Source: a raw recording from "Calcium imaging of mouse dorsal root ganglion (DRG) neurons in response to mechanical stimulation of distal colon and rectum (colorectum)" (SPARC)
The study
The authors keep dorsal root ganglia (DRGs) connected to the colorectum ex vivo, in warm Krebs solution, and image sensory neurons during mechanical and chemical stimulation of the gut, to characterise colorectal afferents and locate them in the DRGs.

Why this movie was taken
It is one of many recordings collected across ganglia, mice and stimuli, not chosen for what it shows. It films the L1 DRG of a female mouse, 16 weeks, zymosan group. VGLUT2 neurons express GCaMP6f (VGLUT2-Cre x Ai95D), brighter when calcium rises. The stimulus, read from the file name, is probably graded colorectal distension (15 to 60 mmHg); onset times are not recorded. Only a small share of the neurons serve the colon. Top: widefield fluorescence, reduced in size. Bottom: same field, aligned, each spot's rise over its baseline relative to its surroundings (black none, white 4%), lightly smoothed; it hides whole-field changes, and focus shifts, movement or debris can light it up. Rings or crescents when tissue shifts are probably dust. 175 frames cover about 35 s (about 0.2 s apart; timing from this mouse's other recordings); one frame in 12 was kept, so brief events can be missed. Scale not recorded.

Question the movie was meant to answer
Do any neurons in this ganglion change calcium during the recording, and if so where and when?

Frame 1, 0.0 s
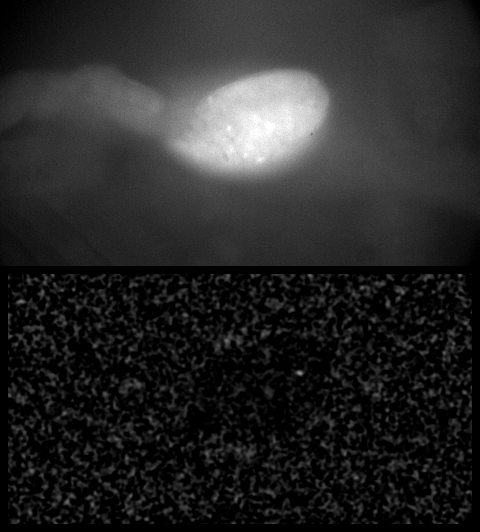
The L1 dorsal root ganglion is the bright oval packed with sensory cell bodies; a dimmer nerve or root trunk leaves its tapered end, carrying their axons. Each neuron sends one axon branch to the periphery and another to the spinal cord. When colorectal distension stretches a mechanosensitive ending, spikes travel centrally past the ganglion. In sensory neurons generally, spikes that invade the soma open voltage-gated calcium channels, and GCaMP6f brightens within a fraction of a second, then fades as calcium is pumped out or buffered. Graded pressure should therefore recruit the few colonic afferents here according to threshold, while neighbours serving skin, muscle or other viscera stay quiet. Zymosan, an inflammatory agent, may have sensitised some endings, but one recording cannot show that.

At the start the ganglion is largely at rest. Its broad glow is baseline GCaMP6f, much of it out of focus, and the brighter somata near the middle and lower margin probably hold more indicator or more resting calcium; brightness alone does not mean firing. One compact, soma-sized spot in the half away from the trunk stands slightly above its baseline. It could be a neuron with raised calcium, ongoing or spontaneous, but a single frame cannot exclude movement or debris.

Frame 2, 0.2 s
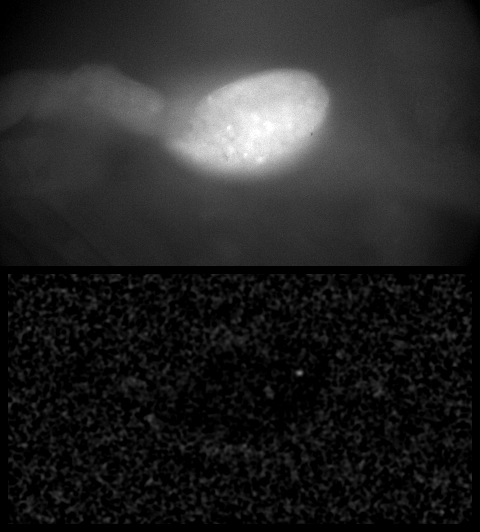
The same single neuron-sized spot, in the half of the ganglion away from the trunk, still stands above its baseline at the same place, while the flicker around it has faded. This makes random camera noise a less likely explanation and favours one soma holding slightly raised calcium. It does not show new firing: GCaMP6f and somatic calcium typically take several tenths of a second or longer to recover, so calcium left from spikes before the recording would look much the same as ongoing discharge. A fixed speck or a small focus change also remains possible, and smoothing may link neighbouring frames.

No other neuron clearly joins it. The faint patch by the tapered end lies at the tissue edge and is barely above the flicker, so it is probably slight movement rather than axonal calcium. The ganglion shows no sign of the recruitment expected from an effective distension, and one cell active this early could simply be spontaneous.

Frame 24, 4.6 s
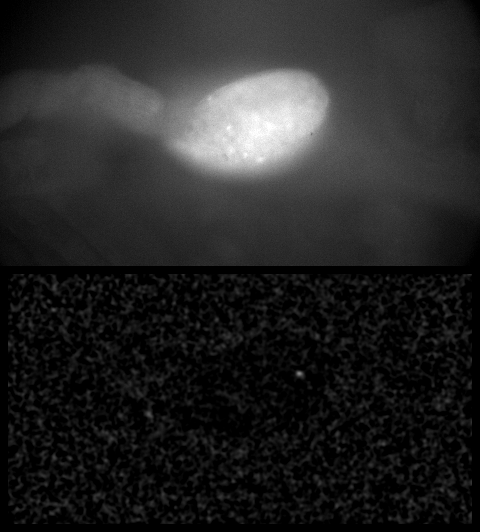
A second neuron, near the ganglion's lower margin, fires a brief burst and probably a smaller one soon after. Its soma starts to brighten by 0.6 s, peaks near 1.6 s at about 3.6% above its surroundings, and is nearly back to baseline by 2.6 s; at 3.0 s it rises again in exactly the same place, to about a third of that height, and is gone by about 4 s. A climb over a second suggests several spikes loading the soma, and the fast fall suggests spiking stopped and pumps and buffers took over. GCaMP6f in DRG somata usually recovers within 1 to 2 s (PMC6513768), as here. The tissue hardly moves, so a shift is an unlikely cause.

The first cell stays above its baseline but waxes and wanes, higher around 2 and 3 s and lowest near 3.6 s, with no overall decline by 4.6 s. Leftover calcium from earlier spikes is now a weaker explanation; continuing, uneven discharge fits better than a fixed speck. The patch at the tapered end comes and goes at the tissue edge, so it cannot be assigned to a cell.

One bursting cell beside one tonic cell is not the spreading recruitment expected of rising pressure. Without the stimulus onset, spontaneous firing and a distension response cannot be told apart.

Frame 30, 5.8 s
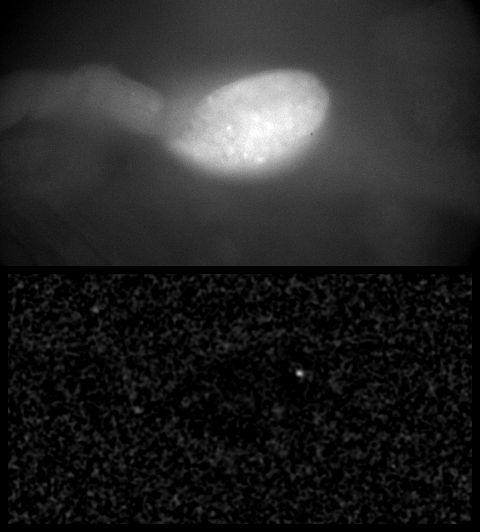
The first neuron, in the half of the ganglion away from the trunk, raises its calcium further. After its low point near 3.6 s its signal climbs in place to about its highest level so far at 5.8 s. A rise on top of an already raised level suggests that its discharge is quickening, adding calcium faster than pumps and buffers remove it; a fixed speck would not brighten like this, and no tissue shift of matching size accompanies it. The spiking is probably uneven rather than steady.

A further cell may be joining near the lower margin, beside the second neuron: a soft patch there is absent at 4.6 s, appears around 5.0 s and grows slowly until 5.8 s. It is still faint, so it could be the start of calcium loading in a soma below focus or slight movement.

The patch near the tapered end fades, and another appears a little farther out, beside the trunk rather than in the ganglion. A soma would stay put, so movement or drifting debris is the likelier cause there.

The second neuron stays quiet. Recruitment of a group is still absent, which fits subthreshold pressure, no stimulus yet, or few colonic afferents in focus.

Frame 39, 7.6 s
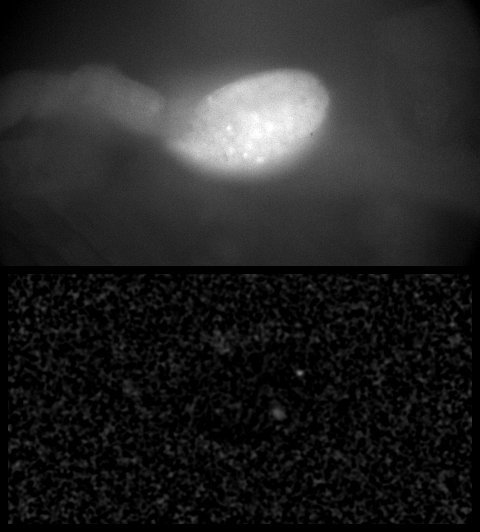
A third neuron near the ganglion's lower margin, in the half away from the trunk, is raising its calcium gradually. Its broad patch stays put and climbs steadily from 5.8 to 7.6 s, to about 1.4% above its surroundings. Such a slow ramp fits repeated spikes adding calcium faster than it is cleared, and the soft outline suggests a soma below focus. It is not the cell that burst at 1.6 s: its centre lies about one soma's width away, so two neighbours are active at different times and with different patterns.

The first cell passes its maximum around 6.0 s and weakens from about 6.4 s, but is still well above baseline at 7.6 s. Its discharge has probably slowed rather than stopped.

Diffuse patches also appear along the upper ganglion edge and beside the trunk, probably from slight movement. The tissue itself stays nearly still and its somata keep the same sharpness, so a tilt that brightens one cell and dims the other is unlikely. Two or three independently active cells are still not clear recruitment by distension.

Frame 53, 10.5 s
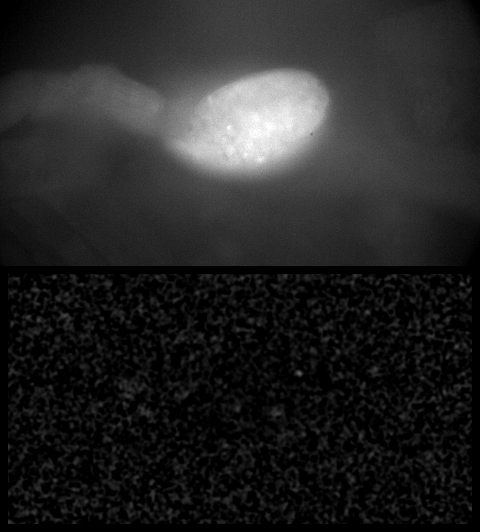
The third neuron, near the lower margin, carries its slow calcium ramp to a peak and then begins to recover. Its patch keeps climbing to about 1.9% near 8.9 s, with no more than a brief pause around 8.0 s, then falls gradually; at 10.5 s about half the signal remains. A rise over some 4 s and a decline over more than a second are slower than the second neuron's burst, so this looks like a train of spikes that thins out rather than one that stops abruptly, although blur from a deep cell could also soften its time course.

The first cell also declines through this interval, from about 2.4% near 8 s to about 1.6% by 10.5 s, with a short dip near 10 s. Its tonic discharge is probably slowing. The two cells do not follow one another: the first was already falling while the third was still rising, which argues against a shared focus shift.

Faint haze at the tapered end and among the central somata is too weak and diffuse to count as firing. Activity remains confined to a few cells with separate time courses, and nothing here is obviously tied to sustained distension.

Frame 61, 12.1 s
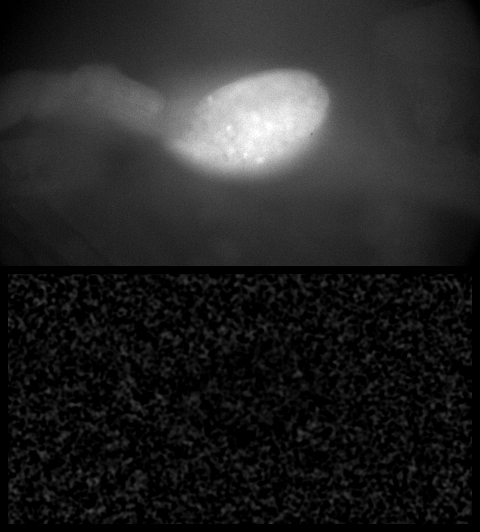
The three active neurons come to rest one by one. The second neuron, near the lower margin, fires once more: a compact spot at the site of its 1.6 s burst rises from about 10.7 s, peaks around 11.3 to 11.5 s at less than half of that first burst, and is gone by 12.1 s. A few spikes could do this. A spot beside the tapered end, just outside the packed somata, brightens at the same time; but that patch also rose around 4 and 8 s while this neuron was quiet, so the match is weak evidence for shared movement.

The third neuron, its neighbour, simply keeps declining and is close to baseline by 12 s, completing a slow recovery of about 3 s. The first neuron, in the half away from the trunk, fades to a trace by 11.5 s, rises slightly around 11.9 s and is faint at 12.1 s, as if a last few spikes interrupted clearance.

No group of neurons is recruited; activity is ending rather than spreading, so nothing here marks a distension response.

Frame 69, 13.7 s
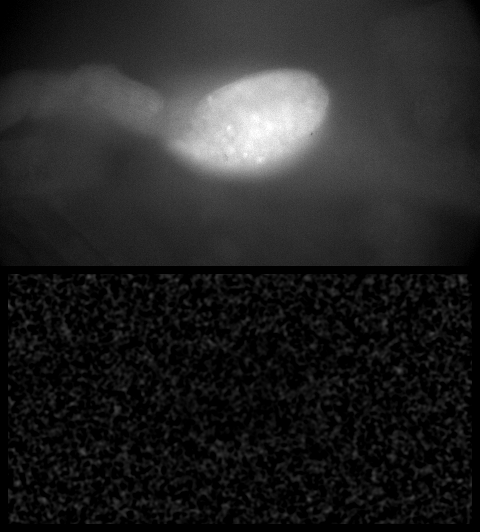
The ganglion falls fully to rest. The first neuron loses its last trace by 12.7 s, so its raised calcium, present since the start, has now been cleared and any remaining discharge is too slow to load its soma. The two neighbouring cells near the lower margin remain undetectable, and no other soma-sized spot rises and holds above the flicker before 13.7 s. The flicker is lower over the bright cell bodies than around them, so a sizeable transient in a focused soma should have shown. A few spikes in a deep or blurred neuron could still be missed.

The only other change lies outside the packed somata, at the lower edge of the trunk near the tapered end, where a faint, elongated patch is clearest around 12.7 s and is essentially lost by 13.1 s. Axons passing there could in principle raise calcium, but no soma joins them and the patch follows a tissue edge, so slight movement is more likely.

This quiet stretch fits no effective distension yet, or no responsive colonic afferents in focus.

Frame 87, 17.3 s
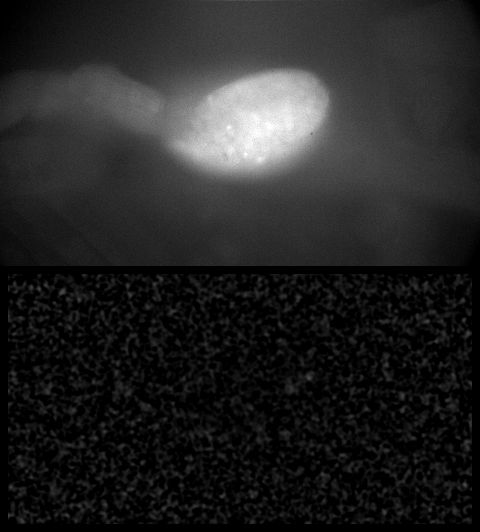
A neuron in the trunk-side half of the ganglion, just inside the upper margin, probably fires briefly. A faint soma-sized spot appears there at 14.3 s, is clearest at 14.5 s at a little under 1%, and is gone by about 15.2 s. That size and duration fit one or a few spikes: in this kind of preparation GCaMP6f resolves single spikes and recovers within 1 to 2 s (PMC6513768), and out-of-focus glow would dilute the signal. The tissue stays still, so movement is an unlikely cause, but one small event could still be chance.

From about 16.9 s a second soma, in the half away from the trunk, gains calcium and still stands out at 17.3 s, with a fainter, more diffuse neighbour. It lies more than one soma's width from the first neuron, whose own place stays within the flicker, so this is a different cell and not the first one resuming. Its growth in place suggests repeated spikes; the fainter neighbour is too weak to call.

The weak haze along the trunk's lower edge around 16.7 s fits movement, with no soma clearly joining it. Separate single cells are still not recruitment by distension.

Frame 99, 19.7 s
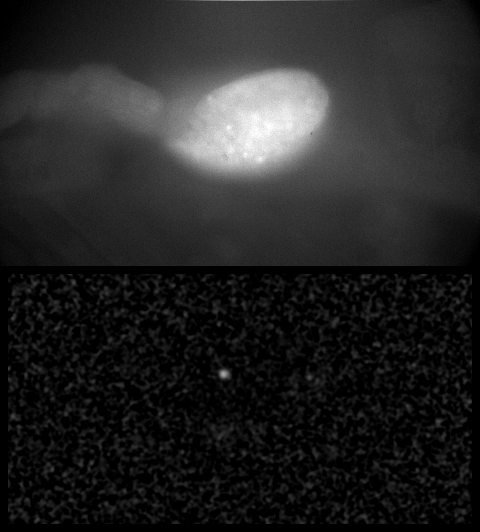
The neuron in the trunk-side half of the ganglion, just inside the upper margin, now fires a much stronger burst than its faint event near 14.5 s. Its soma is barely distinguishable from the flicker at 18.9 s, stands out at 19.3 s and brightens in the same place by 19.7 s. A climb lasting most of a second is too slow for a single spike and fits several spikes opening calcium channels faster than pumps and buffers can compensate. A focus shift should also disturb nearby somata or the tissue edge, and only weak haze near the lower margin accompanies it. The decay has yet to be seen.

The soma in the half away from the trunk that began to rise around 16.9 s is clearest around 17.7 s and then declines slowly, but still holds a weak signal at 19.7 s. About 3 s of raised calcium, averaging roughly 1.6%, is too long for one spike and suggests slow continuing discharge, while its fainter neighbour is lost.

These two cells could be colonic afferents crossing their pressure thresholds or spontaneously active neurons; location and timing alone cannot say which.

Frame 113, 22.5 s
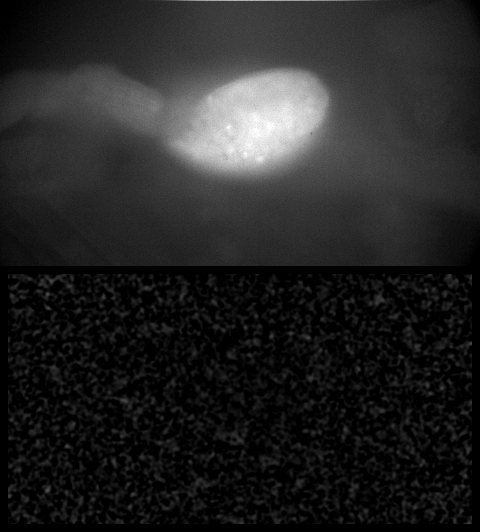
The neuron in the trunk-side half of the ganglion completes the clearest calcium transient so far, its second after the faint one near 14.5 s. Its soma, already bright at 19.7 s, peaks around 20.1 s at about 3.5% above its surroundings, has lost about two thirds of that by 20.7 s, is a trace by 21.3 s and is gone by about 22 s. It stays in one place while neighbours remain quiet, which makes drifting debris or a focus shift unlikely. A short burst of spikes probably loaded the soma for about a second; the fall would then be pumps and buffers removing calcium after spiking stopped, at the 1 to 2 s pace reported for GCaMP6f in DRG somata (PMC6513768). Out-of-focus glow dilutes the peak, so it cannot give a spike count.

The cell farther from the trunk loses its signal by 20.1 s, and no other soma follows clearly, although a weak haze appears at the lower margin after 21 s. A slowly adapting afferent would be expected to keep firing through sustained distension, so two separate brief events better fit a rapidly adapting ending, passing stimuli or spontaneous discharge.

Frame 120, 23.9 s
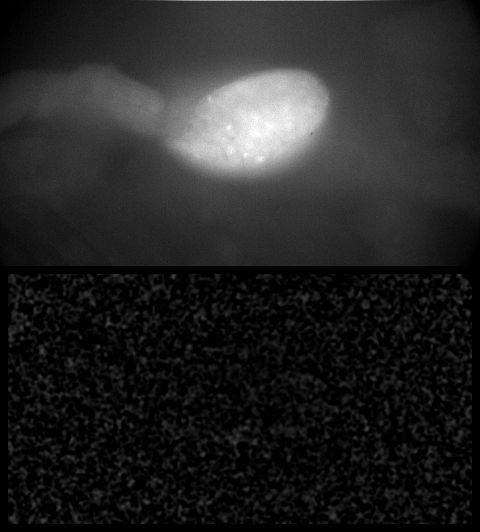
The trunk-side neuron stays silent: its place near the upper margin remains within the flicker from 22.5 to 23.9 s, so its soma has recovered and it has not fired again strongly enough to detect. With its two events more than 5 s apart, it looks like an occasional, irregular burster rather than an ending held under maintained stretch, although a rapidly adapting afferent would also fall silent during steady pressure.

A weak, diffuse haze at the ganglion's lower margin, near the middle of its length, is the only feature that persists, and it strengthens a little, from about 0.4% to 0.7% above its surroundings. It stays in place without sharpening into a soma. This could be a deep neuron slowly gaining calcium; a small change at the blurred tissue edge remains possible, but the tissue moves very little over this stretch.

No other cell is recruited, so a distension response is still not shown.

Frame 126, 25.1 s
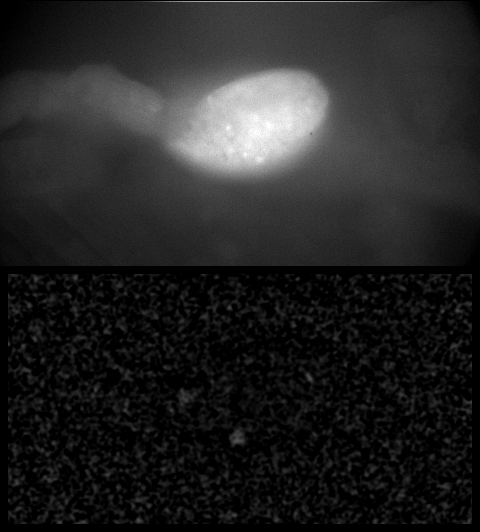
A neuron at the ganglion's lower margin, near the middle of its length, loads calcium. Its haze tightens in place into a soma-sized spot by 24.5 s, is clearest around 24.7 to 24.9 s at nearly 2%, and still stands out at 25.1 s. A build-up over about a second, following the slow gain before it, fits repeated spikes adding calcium faster than it is cleared. The tissue makes a small abrupt shift at 25.1 s, but the soma had already brightened by then and the other somata keep their sharpness until that moment, so movement is not what started the signal.

In the half away from the trunk, a fainter narrow spot persists from about 24.1 s. It sits on the cell that was active from about 17 to 20 s, not on the first neuron, so the same cell is probably discharging again. A broad patch near the tapered end appears clearly only at 25.1 s, with the shift, and is probably movement. Two cells rising within about half a second could share an afferent drive; that is too few to call recruitment by distension.

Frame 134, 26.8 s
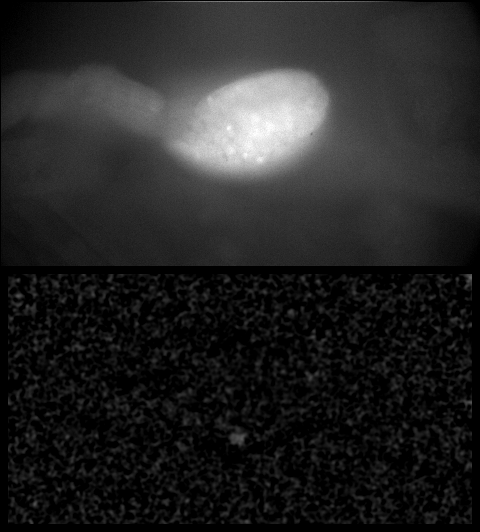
The neuron at the ganglion's lower margin keeps its calcium raised: its soma-sized spot stays in place from 25.1 to 26.8 s at about 1.4%, varying only slightly. The trunk-side neuron cleared its burst within 1 to 2 s, so a plateau lasting at least 2 s suggests that continued spiking is offsetting clearance here, although a deep or slowly recovering cell could also hold its signal. The tissue makes two small abrupt shifts, at 25.1 and 26.5 s, and the signal keeps its level through both, which weakens displacement as its cause. A lasting offset at this blurred edge remains possible.

The cell in the half away from the trunk also holds a weaker signal throughout, dipping around 26.1 s and recovering. Its spot is sometimes streaked, as the shifts would make it, but its rise came before them. The patch near the tapered end fades within about a second.

Two cells with raised calcium over the same 2 s could share an afferent drive, or be tonically active for separate reasons. They could be slowly adapting colonic afferents, but nothing in the recording links them to pressure.

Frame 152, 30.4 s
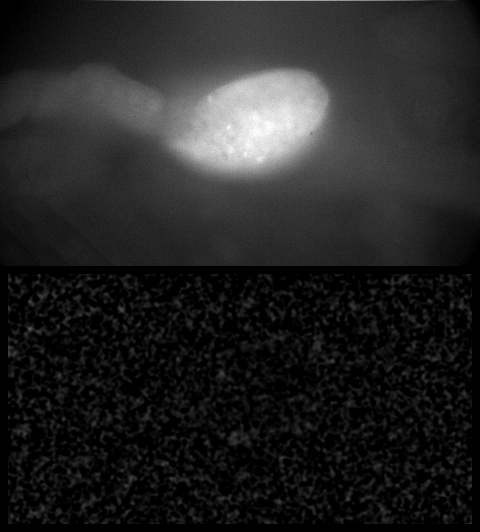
The neuron at the ganglion's lower margin holds its calcium raised until 30.0 s, a plateau of more than 5 s at about 1.4% with no clear trend. If this is calcium, continued spiking balances clearance over that time. Its signal drops abruptly at 30.2 s and is only a faint trace at 30.4 s, but the drop begins in the same frame as the largest sudden shift of the tissue. The soma loses its whole signal in 0.2 s, faster than GCaMP6f normally decays, so displacement rather than the end of spiking is the likelier cause.

The cell in the half away from the trunk keeps its weaker signal to about 28.3 s, is clearest around 27.8 to 28.0 s and is lost by 28.8 s, with a doubtful return near 29.6 s. Its second bout of raised calcium therefore lasted about 4 s. At 28.2 s a spot brightens close to the trunk-side neuron, but slightly off its centre and together with a brief sideways jerk, so it is probably movement. A faint spot at that neuron's own place at 30.4 s is too new to call.

Two long, weak bouts could reflect maintained distension or tonic discharge; recruitment is still not shown.

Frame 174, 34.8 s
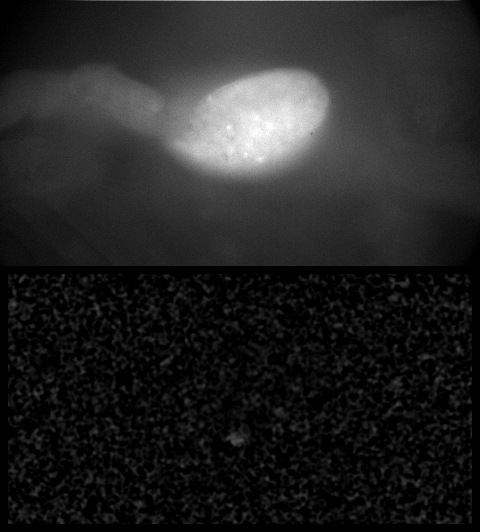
The neuron at the ganglion's lower margin still holds its calcium raised. Its signal is back in place by 30.8 s, within 0.6 s of the tissue shift, and stays at about 1.0 to 1.4% until 34.8 s, with only a shallow dip around 32 to 32.8 s. A plateau of about 10 s, at one level through several small shifts and with no measurable change in the sharpness of other somata, fits tonic spiking balanced by clearance better than bursts or focus drift. A lasting offset at this blurred edge cannot be fully excluded.

The trunk-side neuron probably fires again: a soma-sized spot at its exact place is clearest at 30.6 to 30.8 s, at roughly 1 to 1.5%, and gone by about 31.5 s. The tissue had already settled, so movement is a weaker explanation. The third neuron, whose slow ramp peaked near 8.9 s, also gains a little calcium around 31.4 s and again from about 33.6 s, still weakly raised at 34.8 s.

The trunk-side cell is therefore an intermittent burster, the lower-margin cell a probable tonic one. Neither can be tied to distension without onset times, and no group of neurons was visibly recruited.

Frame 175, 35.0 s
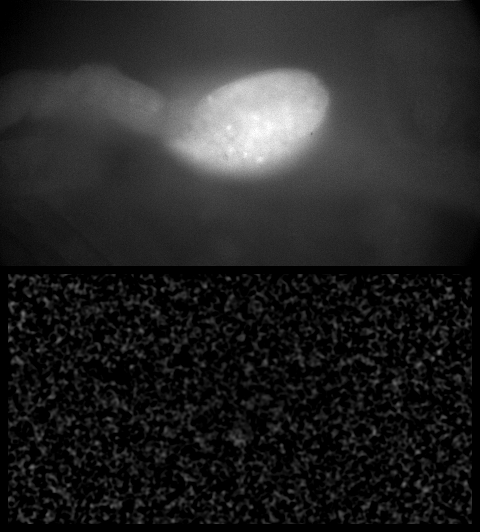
The ganglion ends the recording without a new neuron becoming active. The lower-margin neuron looks fainter at 35.0 s only because the final frame is noisier: the brightness at its place is essentially the same as at 34.8 s, about 1.1% above its surroundings, so there is no sign that its spiking stopped. The third neuron likewise keeps its weak late signal, and the trunk-side neuron stays quiet.

The flicker rises across the whole field, even outside the ganglion, so it is noise and not widespread firing, and it could hide a weak response. The picture is therefore unchanged: a few neurons changed calcium, each on its own schedule, and no recruitment can be tied to distension.

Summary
The L1 dorsal root ganglion houses sensory somata whose axons link peripheral tissue to the spinal cord. In such neurons, spikes reaching the soma admit calcium, which GCaMP6f reports until pumps and buffers clear it. Here most of the ganglion stayed quiet while a few neurons were active on separate schedules. A cell in the half away from the trunk was raised from 0 s, highest near 6.0 s, and back at rest by 12.7 s. Near the lower margin of that half, one neuron burst at 1.6, 3.0 and 11.3 s, while its immediate neighbour ramped slowly from 5 s to a peak near 8.9 s and recovered by 12 s. The trunk-side neuron fired faintly at 14.5 s, strongly at 20.1 s and faintly again at 30.7 s. Another distal cell held weak signals from about 17 to 20 s and 24 to 28 s. A lower-margin cell near mid-length rose from about 24.5 s to a plateau lasting to the end, interrupted only when the tissue jumped at 30.2 s. No group of neurons was visibly recruited together.

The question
The movie answers whether, where and when, but not why. Three neurons very probably changed calcium: the trunk-side cell just inside the upper margin (about 3.5% at 20.1 s), the lower-margin burster (about 3.6% at 1.6 s) and the tonic cell in the half away from the trunk (about 2 to 3.5%, falling from 10 to 12.7 s). All three places are also active in other recordings of this ganglion, which makes specks or chance unlikely. The slow-ramp neighbour (peak 8.9 s), the weak distal cell and the mid-length lower-margin plateau are probable but smaller, at 1 to 2%. Without onset times, none can be assigned to distension or the colon, and deep or brief responses could be missed.

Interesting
1. The trunk-side neuron fires irregular transients here, and stronger repeated ones both in another distension recording and in a mucosal shear recording. Spontaneous discharge is therefore at least as likely as a pressure response; such activity occurs in inflamed animals and is silenced by lidocaine on the nerve (PMC11017743). Moderate confidence that it recurs, low on the cause. Record without a stimulus, with pressure steps logged, before and after lidocaine.

2. The tonic distal cell is raised at the start here and in several other recordings of the ganglion, but in one distension recording it starts at baseline and climbs to about 7% at 9 s. Bleaching cannot explain that, nor can light onset alone. It could be a slowly adapting afferent or a tonically active neuron. Low confidence. Vary light onset and pressure timing independently.

3. Two touching neurons near the lower margin fired differently: brief bursts in one, a slow ramp in the other. Colonic inflammation increases gap-junction coupling among satellite glia in mouse DRGs (PMC4602093), which might be expected to synchronise neighbours; no such synchrony is evident in this pair. Moderate confidence for this pair, none for zymosan's effect generally. Compare neighbour coincidence in zymosan and control ganglia, with and without carbenoxolone.

